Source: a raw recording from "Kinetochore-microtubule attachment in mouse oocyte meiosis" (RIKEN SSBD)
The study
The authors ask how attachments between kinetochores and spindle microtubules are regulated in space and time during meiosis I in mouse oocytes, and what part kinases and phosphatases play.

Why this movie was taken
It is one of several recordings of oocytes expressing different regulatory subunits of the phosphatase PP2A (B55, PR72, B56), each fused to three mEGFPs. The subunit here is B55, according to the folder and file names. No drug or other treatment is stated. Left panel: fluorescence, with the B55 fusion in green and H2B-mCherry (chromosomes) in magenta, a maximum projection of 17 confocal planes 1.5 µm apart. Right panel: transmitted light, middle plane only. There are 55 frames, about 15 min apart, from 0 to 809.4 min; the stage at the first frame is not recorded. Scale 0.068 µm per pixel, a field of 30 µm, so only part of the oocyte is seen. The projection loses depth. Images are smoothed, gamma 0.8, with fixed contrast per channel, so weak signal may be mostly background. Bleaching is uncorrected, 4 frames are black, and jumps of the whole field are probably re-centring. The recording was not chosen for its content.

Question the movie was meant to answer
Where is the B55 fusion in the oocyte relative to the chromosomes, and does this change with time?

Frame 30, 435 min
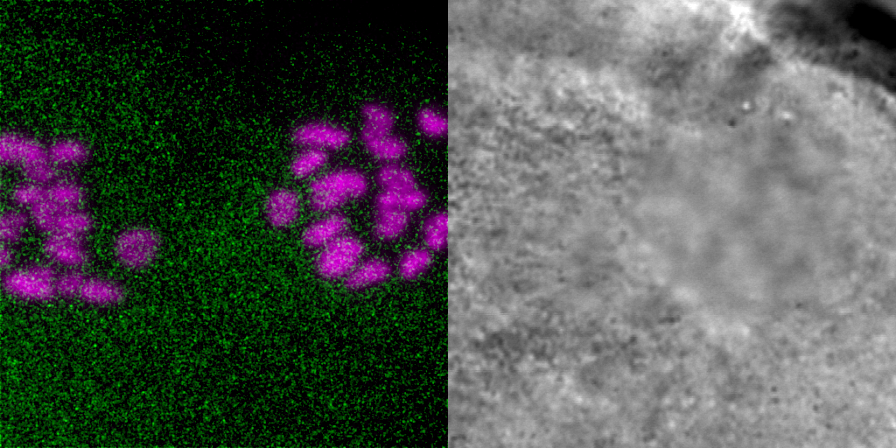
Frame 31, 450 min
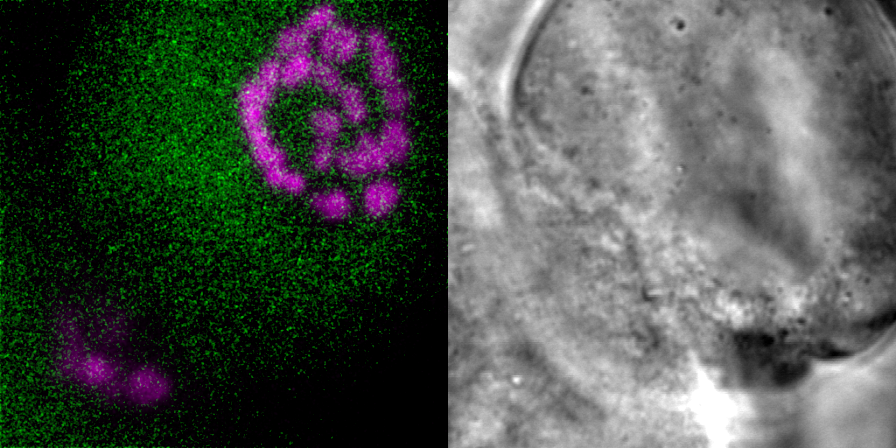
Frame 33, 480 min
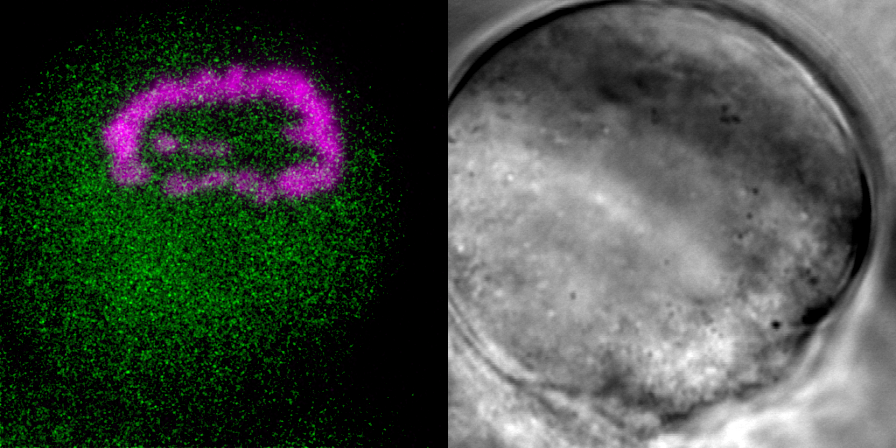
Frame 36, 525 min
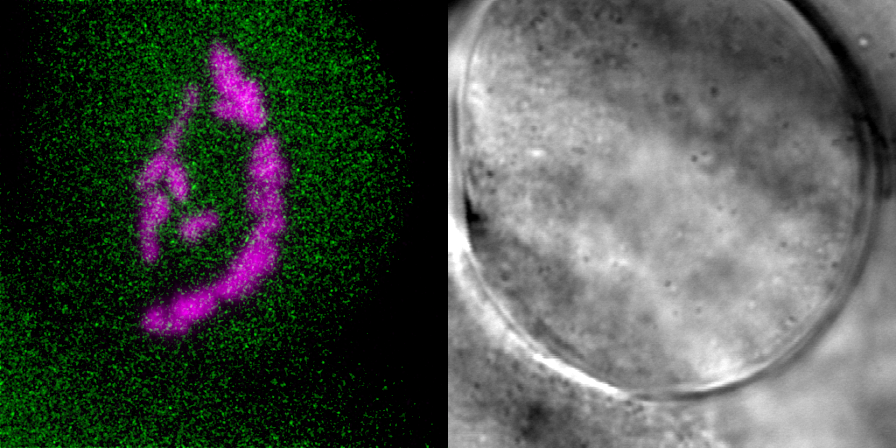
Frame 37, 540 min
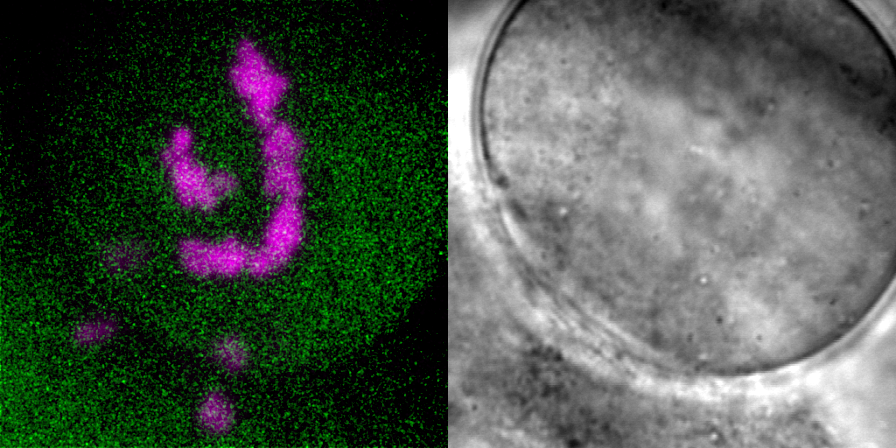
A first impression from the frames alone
The extruded chromosomes form a hollow ring that expands after anaphase. Seen: the H2B-marked set is a ring about 11-13 µm across at 450 min, about 16 by 9 µm at 480 min, roughly 20 µm long at 495 min and about 23 by 13 µm at 510 min. It then opens into segments. Tilt can foreshorten a ring, but it cannot lengthen the longest dimension of a ring already seen partly face-on. Established: telophase chromatin normally draws together. Inference: something keeps pushing the chromosomes outward, such as residual or newly growing microtubules inside the ring, or the chromosomes ride on a spreading cortex or membrane. The ring interior contains B55-filled cytoplasm, so it does not look like an obvious solid inclusion or vacuole.

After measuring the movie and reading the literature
Discarded chromosomes spread into a widening ring
In one mouse egg cell, the chromosomes pushed into the first polar body did not clump at once: over about an hour they spread into a hollow ring that grew from about 15 to 23 µm long, and then broke up.

No cause could be tested here: the movie has no microtubule, actin or membrane marker, and the expanding ring is seen in one oocyte only.

In that oocyte the event is clear. Fifteen minutes after the first anaphase frame, the chromosomes entering the first polar body form a rough ring, 14.8 by 11.4 µm, with several chromosomes inside. It hardly lengthens to 465 min, then grows to 20.4 µm by 495 min and 23.2 µm by 510 min, with an empty centre. It breaks into segments and then clumps from 540 min.

The movie is a maximum projection, so I asked whether projection could produce this. Chromatin entering the imaged depth late is excluded, because summed H2B and area stay nearly constant. A circular ring cannot lengthen by tilting. An elongated flat ring could, but foreshortening the 510 min loop to the 450 min length predicts 63 µm² of chromatin and none in the inner region, against 84.5 µm² and 15% observed. Only a strongly bent loop remains as an escape. The raw stacks would settle it.

Other movies help little. In L18 the polar-body set is seen edge-on as a thin curved band along the far cortex, while the kept set is 9.4 µm across. Lengthening is not shown there, since the band was already 15.8 µm at anaphase and is later cut by the field. In L24 the arc of polar-body chromosomes is seen only when the oocyte set is dispersing as well, so it says nothing about a difference between the two. In L4 a small hollow set is followed by a compact one; if it is the polar-body set, it is a counterexample. Kept sets compact in 3 of 3 movies measured, but the kept set in the main movie was out of view. Thus 1 cell shows the ring and 1 more is consistent with spreading.

The first reader's measurements stand; 'something keeps pushing outward' is untested. Chromosomes held and sliding along the cortex, and microtubules displacing them from the centre, are about equally able to explain it and may act together. A large polar body, protein expression and long imaging may contribute, as there is no uninjected control.

The nearest opened paper, PMC8448345, shows a polarised cortex attracting chromatid clusters in meiosis II. The passages read describe no expanding ring. Searches covered titles and abstracts of open papers only, and the source paper could not be opened. The next step is 3D perimeter from the stacks, then actin and tubulin imaging in H2B-only oocytes.

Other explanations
1. Microtubules in the centre push chromosomes out (residual half-spindle or regrowth). FOR: inner chromosomes are cleared; B55-containing cytoplasm fills the projected centre. AGAINST: L18 shows a thin band on the cortex, not a shell around a ball. No tubulin marker. About 35%; compatible with the cortical hold.
2. Fixed ring seen at changing tilt. A circular ring cannot lengthen by tilt; an elongated one could. AGAINST: predicted area 63 against 84.5 µm² and inner fraction 0.000 against 0.149. A bent, non-flat loop is not excluded. About 6%.
3. Part outside depth or field at 450 min. AGAINST: summed H2B constant within about 4%. About 3%.
4. Passive growth with the polar body. AGAINST: outline not visibly growing. About 5% as sole cause.
5. Inclusion or vacuole. AGAINST: none seen in the middle transmitted plane; green signal in the centre, though this may come from planes above or below. About 3%.
6. Abnormality from a large polar body (about 27-31 µm), fusion expression, or hours of imaging. No uninjected control. About 30% as a contributor.

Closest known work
Nearest, opened in passages: PMC8448345, mouse meiosis II; polarised Ran/Cdc42 cortex attracts chromatid clusters, one entering the second polar body. Same: chromatin near polar-body cortex. Left as new: an expanding hollow chromosome ring in a first polar body, in one cell.
PMC6168559 (opened in passages): meiosis I anaphase with H2B-mCherry; F-actin drives the spindle into the cortex. Same stage and marker; no match for telophase, flattened or compress, and no chromosome ring in the passages read.
PMC11423871 (opened in passages): repulsion between chromosomes perpendicular to the axis in metaphase II spindles; a possible sideways force, but no polar body.
PMC3179692 (opened in passages): actin cap and myosin ring induced by chromosomes in meiosis II; that ring is not chromatin.
Found by search, not opened: PMC4481507, PMC3220673.

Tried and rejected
Missing chromatin at 450 min: rejected, summed H2B constant. Saturation or threshold effect: rejected. Black frames: none in frames 29-37; no repeats or splices seen by eye. Fixed tilted loop: rejected for a flat loop. Green outline as polar-body edge: rejected, it lies inside the transmitted-light outline. Circle fit of the polar body: unstable, not used.
My own claims withdrawn: that L24 supports a polar-body-only effect (its oocyte set disperses at the same time); that L18 shows lengthening (15.8, 15.2, at least 16.2 µm); that B56 expression in L24 argues against a B55 effect.

